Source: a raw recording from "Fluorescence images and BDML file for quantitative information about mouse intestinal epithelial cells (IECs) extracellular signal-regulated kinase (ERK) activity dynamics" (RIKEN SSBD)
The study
The authors imaged ERK activity in mouse small-intestinal epithelium, in a living mouse and in organoids, using the nuclear FRET sensor EKAREV-NLS. Organoids were filmed for a 5-frame baseline, then for 30 frames after TPA, EGF or a kinase inhibitor. Only part of the study is available.

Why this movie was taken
It is one of a collection testing how signalling inputs affect ERK activity. It shows an organoid in Matrigel with EGF/Noggin/R-spondin medium, probably before 100 nM SB590885 (BRAF inhibitor). This is unsure: the archive says "treated", but the file has the 5-frame pre-drug format. Two-photon excitation, 840 nm. Left, grey: sensor brightness (CFP+FRET), showing nuclei. Right: FRET/CFP ratio, blue (1.01, lower ERK activity) through cyan, green and yellow to red (1.52, higher), dimmed by brightness; the range is specific to this movie. Channel order is inferred. Top: maximum projection of 32 planes 4 µm apart, ratio from the brightest plane, so depths are merged. Bottom: plane 16 alone. 0.497 µm/pixel; 5 frames, 60 s apart, 0 to 4.0 min. Background subtracted, lightly smoothed; drift not corrected. Colour outside nuclei does not report ERK.

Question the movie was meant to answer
What is the ERK sensor ratio in individual nuclei of this organoid, and does it differ between nuclei or change over four minutes?

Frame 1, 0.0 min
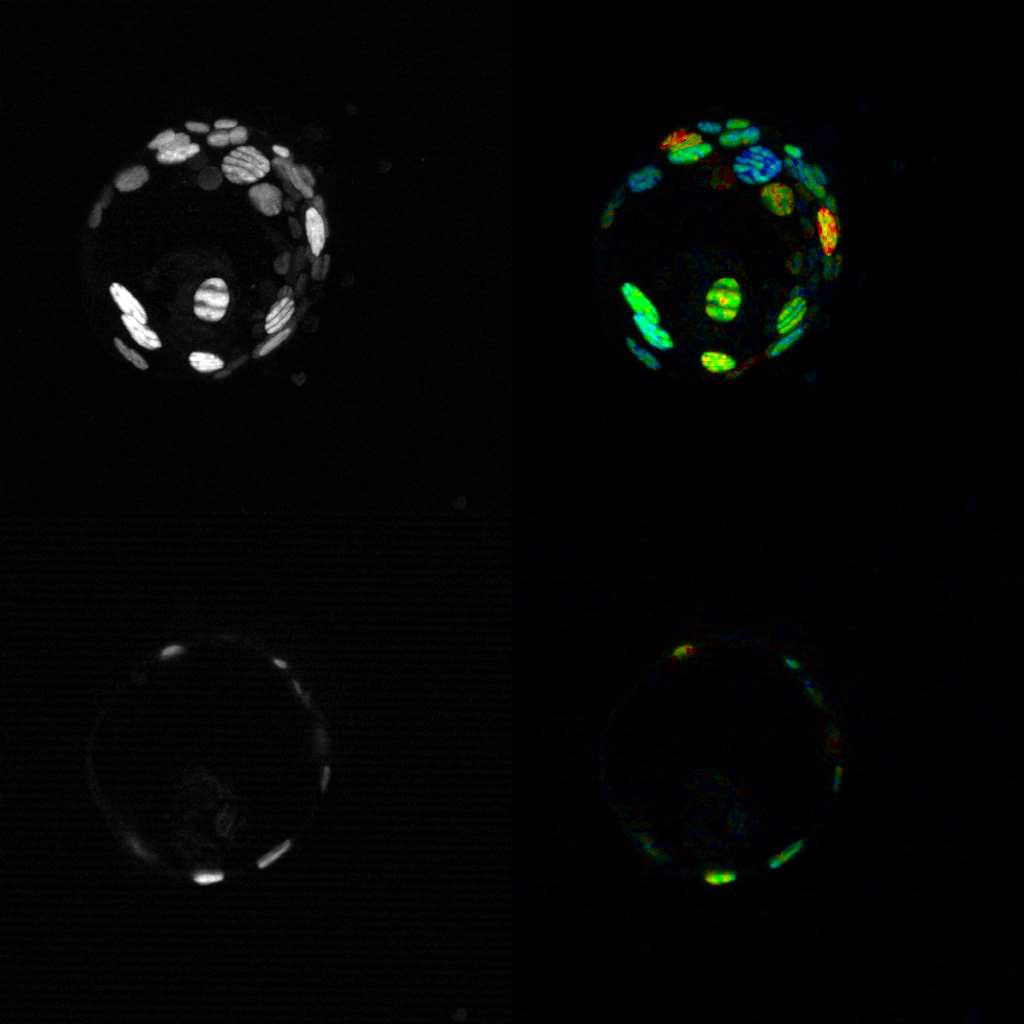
This organoid is a closed epithelial sac, roughly 120 µm across. A single layer of cells surrounds a lumen, and in the single plane their nuclei lie as thin, flattened profiles along the wall. That suggests a stretched, cystic epithelium, and no crypt-like buds are visible. Faint material inside the lumen may be shed cells or debris.

EGF in the medium should keep EGFR signalling through RAS, RAF and MEK to ERK. Active ERK phosphorylates EKAREV-NLS in the nucleus, which folds the sensor and raises FRET; phosphatases reverse this, so the ratio reports the balance between the two. The planned test is probably BRAF inhibition by SB590885. In cells with normal BRAF, such inhibitors can either lower ERK activity or paradoxically raise it through RAF dimers; in mouse embryonic stem cells 1 µM SB590885 evoked a broad ERK pulse (PMC10257726). So the resting state matters.

At this first time point, ERK activity is uneven between cells. Two cells stand near the top of the range, with ratios of about 1.42: one on the side wall, and one in a cluster beside the upper pole. A large nucleus near the upper pole is near the bottom, at about 1.1, and most are intermediate. Close neighbours differ: the high cell beside the pole overlaps one at only about 1.22, so each cell probably sets its own activity despite shared medium. Sensor brightness reflects expression and depth rather than ERK, and the stripes within nuclei are probably projection or motion artefacts.

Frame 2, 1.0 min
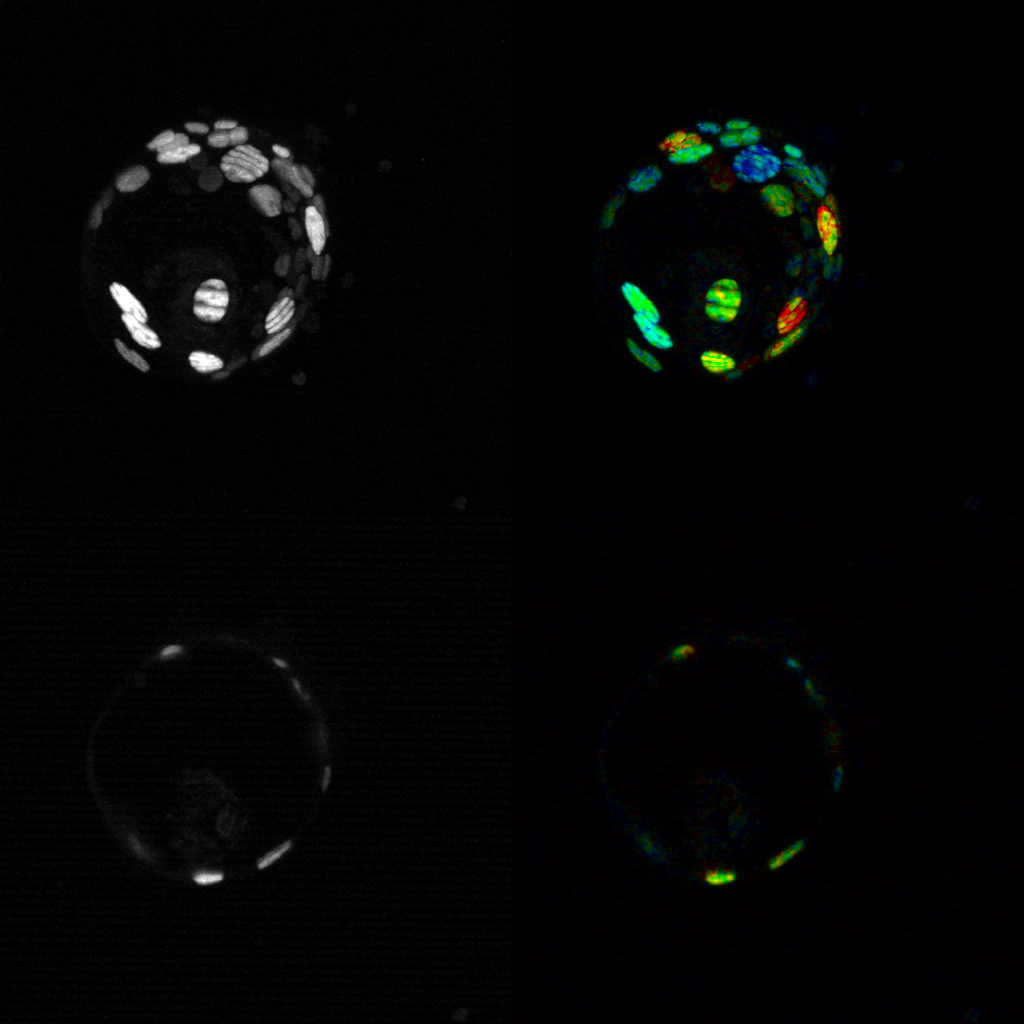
One cell on the lower flank of the wall switched on ERK within a minute. Its nucleus went from an intermediate ratio, about 1.27, to near the top of the range, about 1.48, while its sensor brightness and shape stayed about the same, so neither expression nor movement readily explains the jump. The flattened nucleus beside it also rose, from below mid-range to above it. The single plane shows a smaller rise in that nucleus too, so it is not just a merging of depths.

Most other bright cells held their state: the high nucleus further up the wall stayed high and the large one near the upper pole stayed low. Two smaller changes ran in opposite directions. The high cell beside the upper pole slipped, in the projection and the single plane, while a dim profile on the opposite flank began to rise.

A change in the medium would probably have reached all cells alike, so the triggers are more likely local, such as a burst of EGFR or ErbB2 signalling. In cultured kidney epithelium, an active cell can activate its neighbours through ADAM cleavage of EGF-family ligands (PMC6387119). That could explain the lower-flank pair, but both rose within one interval, so the order is unresolved.

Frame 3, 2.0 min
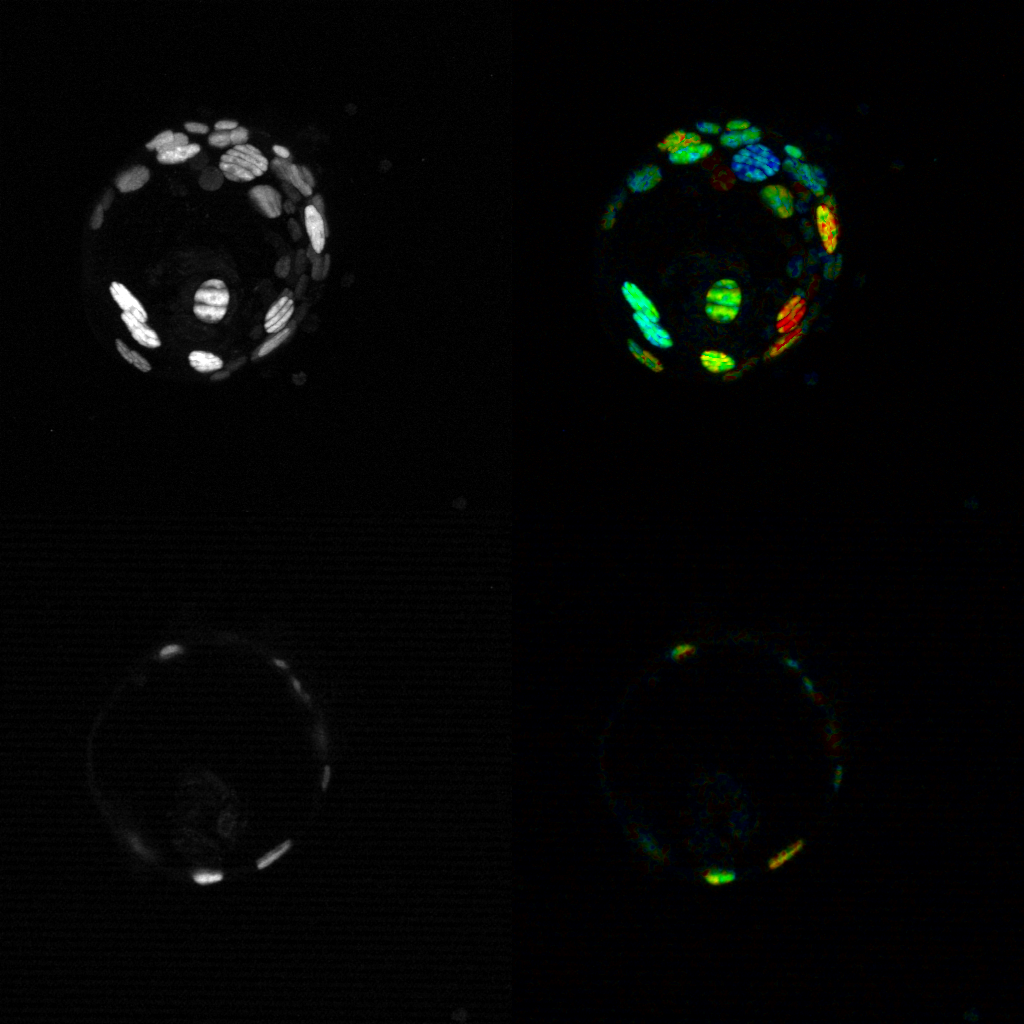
The flattened cell on the lower flank is still raising its ERK activity, now close to its partner's level. Its nuclear ratio climbed from about 1.34 toward the top, in both the projection and the single plane, while brightness and position held. The partner, which made the larger jump first, remains high, so this looks like a step or the early part of a pulse; its peak may be hidden by the top of the display range.

The flattened cell's later approach to the top fits a signal passed from its partner, such as shed EGFR ligand, but a shared stimulus with a slower response would look the same. In mouse skin, relayed ERK activity spreads at about 1.5 µm/min (PMC4337632). At that speed the roughly 15 µm between these two nuclei would take about 10 min, so relay would have to be much faster here.

A second activation is under way far from this pair. A dim profile on the opposite flank, perhaps two abutting nuclei, has climbed over two successive intervals from about 1.15 to 1.29, and both its ends rose. Its signal is weak, but equally dim nuclei elsewhere changed much less.

Brighter cells elsewhere, including the intermediate pair on that opposite flank and the low nucleus near the upper pole, barely changed. This again argues against a medium-wide stimulus.

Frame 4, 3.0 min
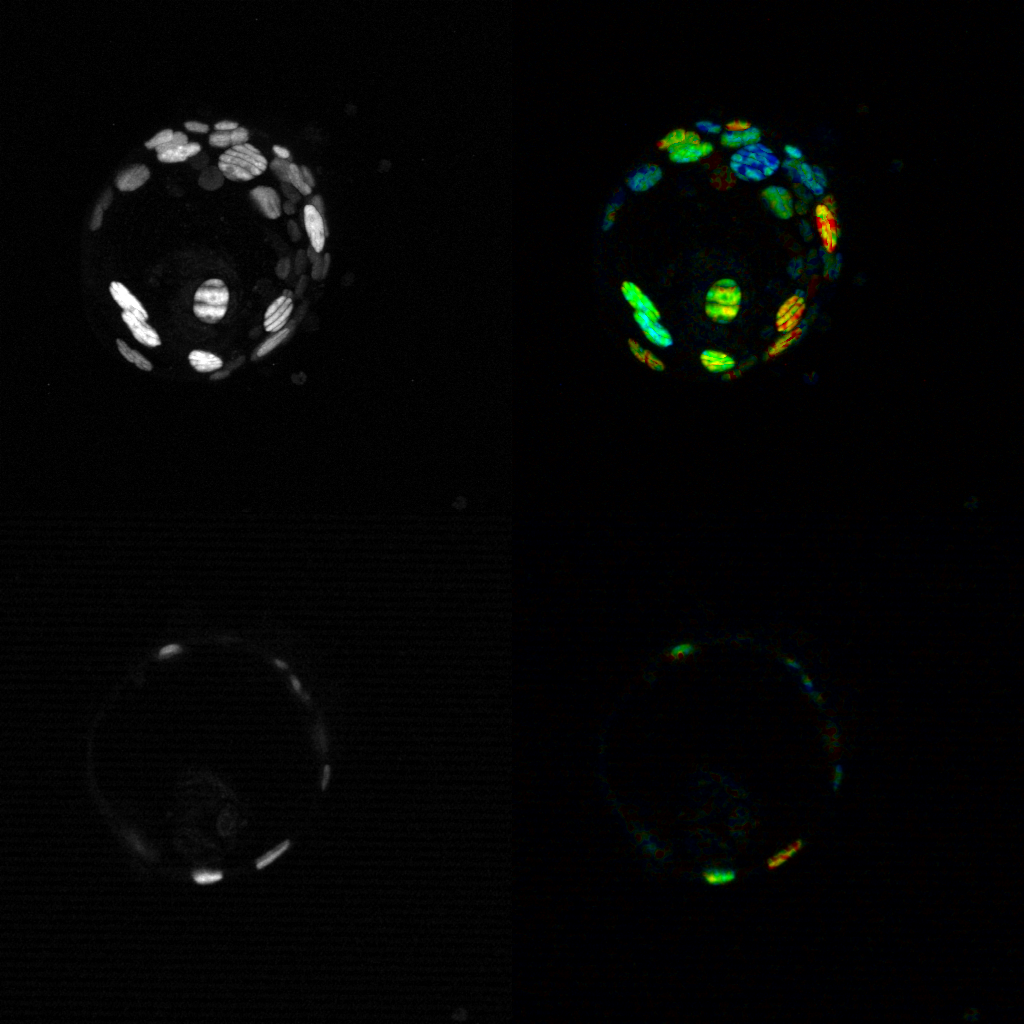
ERK is switching on in one cell as it starts to switch off in another. A small nucleus at the upper pole jumped from about 1.25 to 1.40 in this one interval, with little change in sensor brightness, while the nuclei touching it stayed low. So an abrupt activation can occur in one cell without visibly recruiting its neighbours. The dim profile on the opposite flank also kept climbing, to about 1.37, a rise of about 0.2 from its start and similar in size to that of the lower-flank pair.

The cell that switched ERK on first, on the lower flank, is coming down. Its nuclear ratio fell from the top of the range to about 1.42, still above its starting level, while its brightness and shape held. Phosphatases are therefore probably beginning to outpace ERK on the sensor. This favours a pulse over a lasting step, although one interval of decline is thin evidence. Rapid ERK feedback onto SOS or RAF, or a fading receptor signal, could cause it; newly made phosphatases would probably be too slow. Its flattened neighbour stays high in both views, a lag that fits relay but also a slower response to a shared stimulus.

The high cell on the side wall remains high and the large one low, but the cell beside the upper pole that began high has now declined to about 1.31. Among the paired opposite-flank cells, the upper one edged up slightly.

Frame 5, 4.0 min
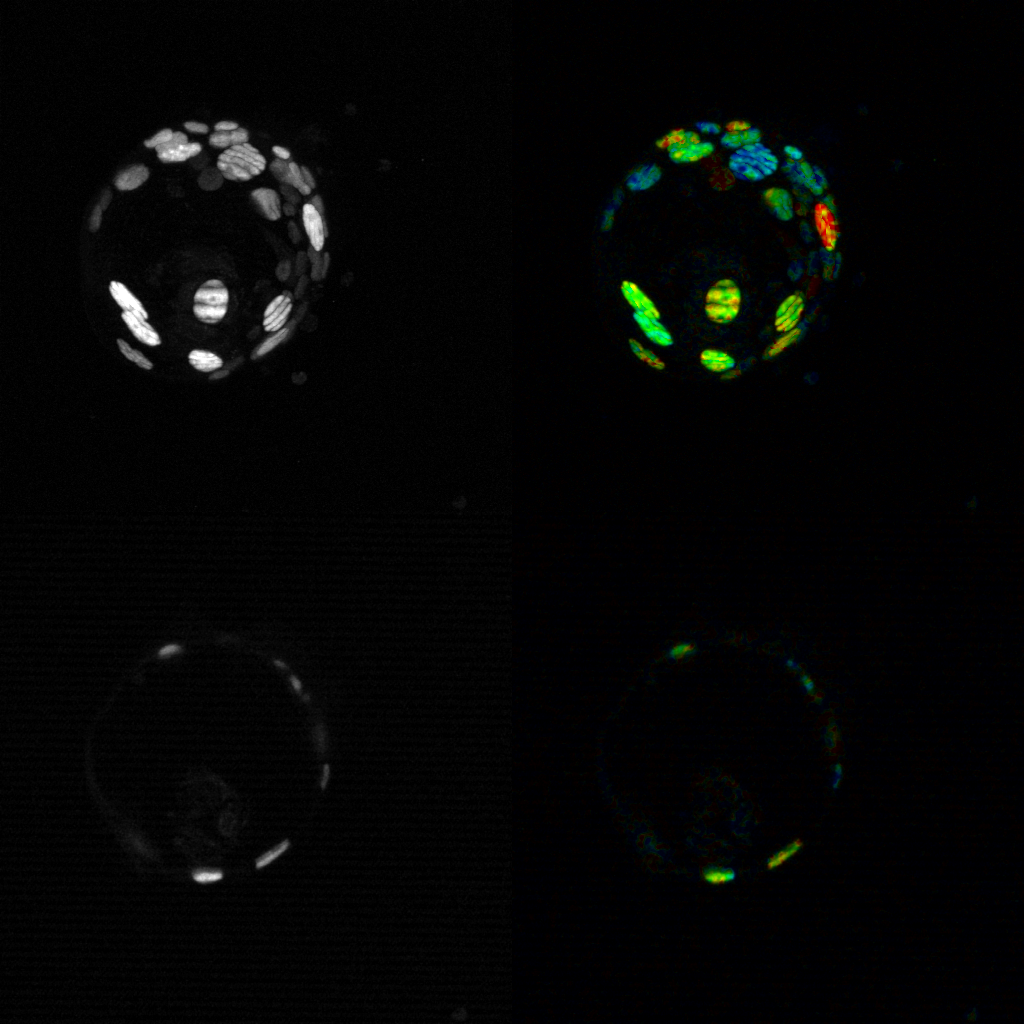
Both cells of the lower-flank pair are now switching ERK down, but to different extents. The first riser's nuclear ratio fell further, to about 1.33, undoing most of its rise, so its activation was a pulse of a few minutes. Its flattened neighbour, still high a minute ago, fell in both the projection and the single plane, but only to about 1.37, well above its starting 1.21, so its pulse is not complete. Phosphatases are probably now outpacing ERK on the sensor in both cells, as upstream signalling fades or feedback restrains it. The later riser also fell later, which fits relay but does not exclude a shared stimulus with a slower response.

The decline is not general. The small upper-pole cell that jumped a minute ago stayed near 1.40, while the dim opposite-flank profile, after climbing for three intervals, slipped slightly. The high cell further up the wall rose even closer to the top of the range, and the opposite-flank pair and the face-on nucleus near the middle of the organoid edged upward. The large nucleus near the upper pole stayed low.

Most nuclei gained a little in this interval, about 0.02, so part of these slow rises may be a shared signal or measurement drift. That cannot explain the lower-flank falls or the much larger jumps. The resting epithelium probably mixes brief pulses, slow drifts and steadier states, and any inhibitor effect must be judged against this cell-by-cell variation.

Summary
This organoid is a closed, stretched epithelial sac, and each cell appears to set its own ERK activity despite sharing EGF-containing medium. ERK phosphorylates EKAREV-NLS and phosphatases reverse this, so each nuclear ratio reports their recent balance. At 0 min activity already differed between neighbours: one side-wall cell and one cell beside the upper pole were near the top of the range, a large nucleus near the upper pole was low, and most were intermediate.

Several cells then changed state at different times. By 1 min one lower-flank cell had jumped to a high ratio, and its flattened neighbour had begun to rise, nearing the top by 2 min. The first cell was declining at 3 min and had lost most of its rise by 4 min, a pulse of a few minutes; the neighbour had only begun to fall. Fading receptor input or rapid feedback, with phosphatases resetting the sensor, probably drove the decline. A dim profile on the opposite flank climbed steadily from 0 to 3 min, a small upper-pole cell jumped between 2 and 3 min and stayed high, and the high cell beside the upper pole declined. Meanwhile the high side-wall cell stayed high and the large nucleus stayed low. Nuclei shifted by no more than about 3 µm, so movement does not readily explain these changes.

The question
The movie answers this partly. Nuclei clearly differ in every frame: decoded from the colour scale, about 1.1 in the large upper nucleus, roughly 1.13–1.35 in most others and 1.4–1.5 in the highest. Ratios also change over four minutes in some cells. The first lower-flank cell went from about 1.27 to 1.49 and back to 1.33; its neighbour from 1.21 to 1.44, then 1.37, with its rise and fall confirmed in the single plane. The dim opposite-flank profile rose from 1.15 to 1.37, the small upper-pole cell from about 1.25 to 1.40, and the cell beside the pole fell from 1.43 to 1.31. Many others hold within about 0.05. Dim and overlapping nuclei are less reliable, and the highest values are clipped. Five frames of one organoid cannot give pulse frequency. The movie shows no identifiable drug response: in two untreated baselines of the same study, a similar minority of nuclei also jump between frames.

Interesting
1. The lower-flank neighbours activated almost together, the flattened one peaking and falling later. This could mean ligand relay or a shared local stimulus. In mouse skin relay runs at about 1.5 µm/min (PMC4337632), far slower than the minute or less seen here, and the small upper-pole cell jumped without its neighbours. I am confident of the first cell's pulse, but not of relay. Faster imaging with EGFR or ADAM17 inhibition, or optogenetic activation of one cell, would test it.

2. The large nucleus near the upper pole kept low ERK activity throughout. It might belong to a different cell type, cell-cycle stage or more stretched cell. The low state is clear, but a few smaller nuclei also stayed low, at about 1.1–1.2, so size alone is a weak explanation. Cell-type and DNA-content staining after imaging, across many organoids, would test it.

3. Slow trends ran in opposite directions: the opposite-flank pair rose late, while the high cell beside the upper pole and a nucleus just below the large one drifted down. These could be parts of longer pulses or slow adaptation. Most nuclei also gained about 0.02 in the last minute, so the late rises may be partly shared drift. I am moderately sure of the changes, and unsure of their cause. Longer untreated recordings with a phosphorylation-dead sensor as control would separate ERK dynamics from measurement drift.

